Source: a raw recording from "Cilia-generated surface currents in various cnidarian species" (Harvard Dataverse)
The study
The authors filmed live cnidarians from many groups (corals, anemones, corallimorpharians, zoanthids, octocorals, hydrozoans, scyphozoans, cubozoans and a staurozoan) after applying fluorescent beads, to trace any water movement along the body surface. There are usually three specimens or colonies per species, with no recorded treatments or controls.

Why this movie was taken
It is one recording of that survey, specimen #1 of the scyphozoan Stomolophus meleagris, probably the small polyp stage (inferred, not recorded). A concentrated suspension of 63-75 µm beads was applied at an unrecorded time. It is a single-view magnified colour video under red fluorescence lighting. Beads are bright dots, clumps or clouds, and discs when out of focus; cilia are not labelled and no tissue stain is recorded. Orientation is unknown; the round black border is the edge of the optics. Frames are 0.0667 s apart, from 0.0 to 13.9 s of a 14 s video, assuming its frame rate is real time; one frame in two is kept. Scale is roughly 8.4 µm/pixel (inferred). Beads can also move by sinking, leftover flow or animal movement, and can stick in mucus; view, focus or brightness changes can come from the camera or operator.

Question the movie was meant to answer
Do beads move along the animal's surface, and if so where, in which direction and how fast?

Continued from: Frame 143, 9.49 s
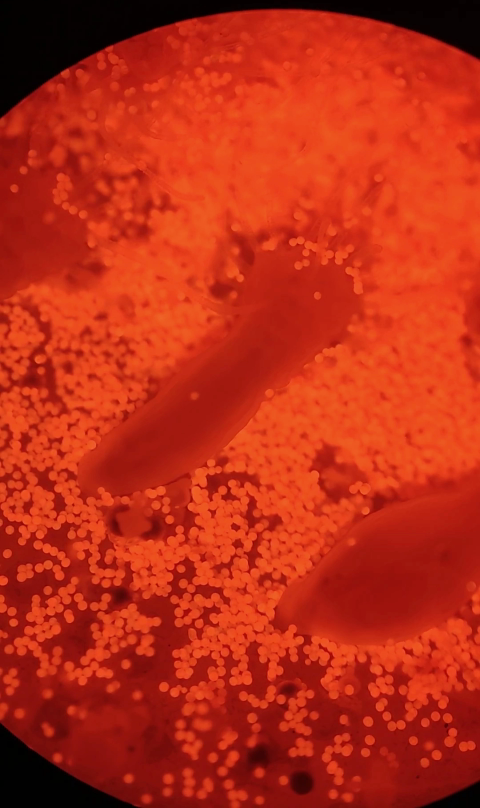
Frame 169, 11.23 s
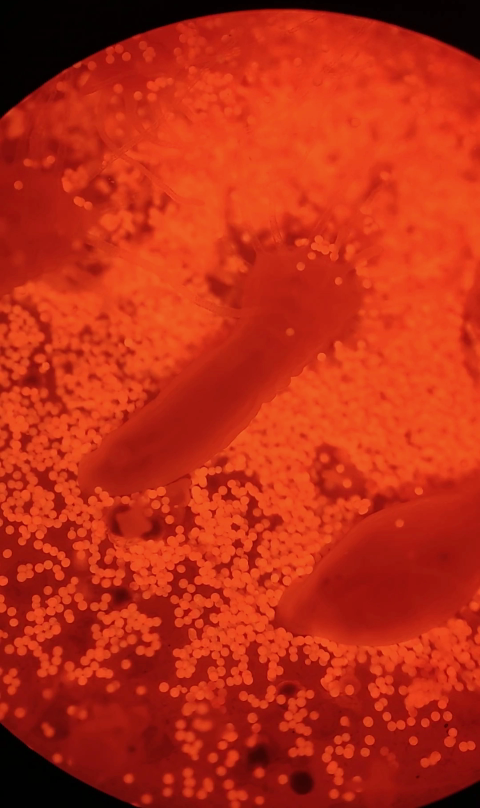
The central polyp still moves beads from base toward mouth end, and its flow slows with position along the body rather than fading with time. The bead followed up the column covers about 0.95 mm, holding near 0.7 mm/s along mid-body, then falling to about 0.3 mm/s as the body widens. A bead farther up the flare makes only about 0.15 mm/s. The bead brakes over nearly bare tissue, so crowding is a poor explanation; more likely the current spreads or turns outward there, or cilia drive it less. Meanwhile the lower body's bead keeps about 0.25 mm/s and floor specks stay fixed, which again favours ciliary pumping.

Around the wide end, fine filaments now stand out radially, like a tentacle crown, and fewer beads remain sharp beside it. Whether those were captured, released or left focus is unclear.

On the third surface, the bead chain splits and one part bunches and blurs near crossing filaments, so the earlier reading of simple shear there is weakened; tentacle contact is possible.

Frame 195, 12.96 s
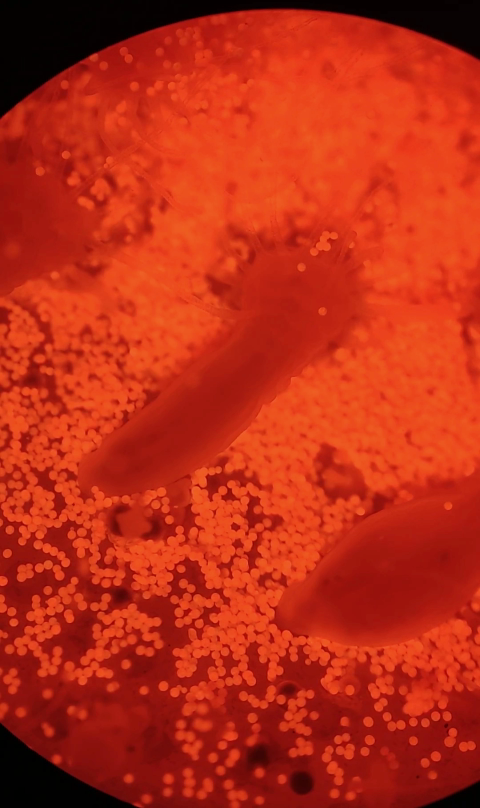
The polyps still drive beads away from their narrow ends, and on the central one the transport dies out near the tentacle crown. The bead followed up its column slows from about 0.26 to 0.11 mm/s as it crosses the flare. A bead farther on hardly moves once it nears the crown, and a small cluster there stays almost in place. Current leaving the tissue probably strands beads there, although mucus or tentacle contact could also hold them. No bead is seen entering a mouth.

The third surface behaves like another such body: beads approach the filaments at about 0.08-0.12 mm/s, and a pair beside the clump is nearly still. Braking beads therefore explain the bunching noted earlier at least as well as tentacle contact. The lower body keeps a steady 0.25 mm/s.

A broad, blurred band swings into view beside the central shoulder within a few tenths of a second and then stays there, probably a tentacle above the focal plane. Floor specks and the bead drift between the bodies are almost motionless, which favours ciliary pumping. Settled beads could resist a weak shared current, though, and all three bodies transport in similar directions, so a small contribution from one is not excluded.

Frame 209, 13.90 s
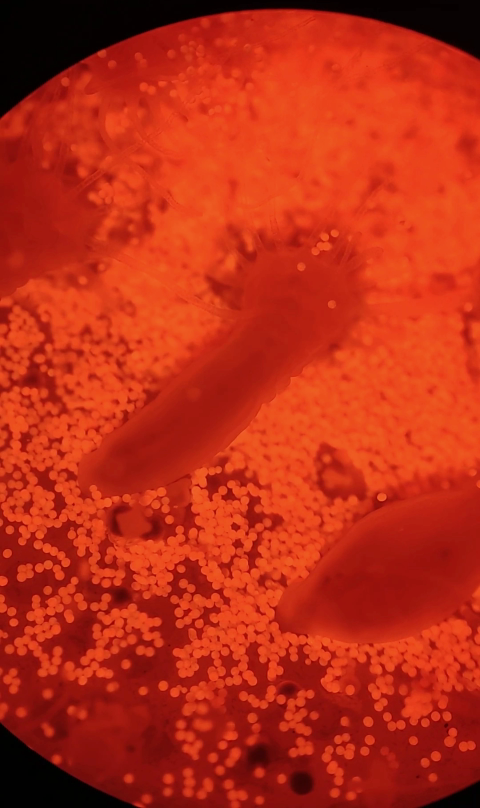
The polyps still transport beads as the record closes, the central and third bodies toward their tentacled ends, and the current again weakens at the crowns. On the central polyp, the bead crossing the flare creeps about 0.11 mm (0.12 mm/s), while the bead ahead and the crown cluster stay put. The lower polyp's bead, heading for an end that lies outside the field, advances about 0.3 mm, slightly faster than before, so the slowdown is not general decay.

On the third body, a bead along the rim moves at roughly 0.27 mm/s, and two beads nearing the filaments continue forward but blur. They may be leaving the tissue with an outward current, though other beads nearby soften too, so a focus change cannot be excluded. Fine filaments along that wide end strengthen its reading as another crown.

Floor specks remain fixed. Over the recording, base-to-mouth ciliary transport is the best explanation, mostly around 0.2-0.8 mm/s on the columns. Cilia remain unseen, a weak shared current is still possible, and neither capture nor ingestion is shown.

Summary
Three probable polyps lie under a heavy bead load. The central one shows a narrow, probably basal end and a wide end fringed with short tentacles. The third shows only its tentacled end, and the lower one only its narrow end and body. At 0-0.7 s, jolts of the view (up to about 0.1 mm) and leftover stirring hid any surface current. Drifts beside the bodies still moved at 0.2-0.3 mm/s around 1.1-1.4 s, then faded to about 0.05-0.1 mm/s by 3-4 s and 0.03-0.04 mm/s by 4.7 s. Beads on the bodies kept going: 0.4-0.8 mm/s along the central mid-column from 0.7 to 3.0 s, and 0.1-0.3 mm/s on the lower body from at least 0.7 s to the end. By 4.7 s the central column was nearly bare. A long tentacle anchored on the third body swept across until it lay on the central shoulder by 7.75 s. From 7.75-11.2 s one bead sped up from the base to about 0.7 mm/s at mid-column, then slowed on the flare, reaching about 0.12 mm/s by 13.9 s. Coordinated epithelial cilia probably drive this, carrying particles toward the crown, where water may leave the tissue. No capture or ingestion was seen.

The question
Partly answered, with strong evidence for movement. Beads travel along the columns away from the narrow end, mostly at 0.2-0.8 mm/s if the frame rate holds, and slow near the crown. The scale looks sound, since isolated beads measure about 62-68 µm across with it. The clearest evidence is that surface beads keep their speed while the neighbouring drift nearly stops, together with late acceleration along the central column. Fixed outlines and floor specks exclude a moving view or stretching body as the cause. Base-to-mouth direction is very likely, though no mouth is visible; two other recordings of this species, one of a strobilating polyp, also show beads moving toward the crown. Cilia as the driver are inferred. All three bodies transport in similar directions, so a weak shared current may contribute.

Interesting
1. Transport is slow at the base, fastest at mid-column and weak on the flare, in the first seconds as in the last. Ciliary density or beat may vary, or flow may turn outward at the crown, as black coral ciliary flow does on its way to the tentacles (PMC13319206). The pattern is fairly certain; the cause is not. Small tracers viewed from the side, with tubulin staining and high-speed imaging of cilia, would separate these.

2. The central column sheds most visible beads within about 5 s, and few stay on the tissue; the lower body clears more slowly. This could be self-cleaning, or delivery toward tentacles that reject inedible particles. Clearance is clear; function is a guess. Compare beads with live prey or food-coated beads, and stain mucus.

3. Bead-poor pockets lie among the crown filaments, and by 4.7 s a dark, bead-free moat is plain around a rounded object near the central base. The pockets could reflect outward flow or tentacle sweeping; the object might be a podocyst (made by some related rhizostome polyps, PMC8445090), a bud or debris. Confidence is low, since focus also changed. Focal stacks, longer recordings, and anaesthetised or dead polyps would test this.

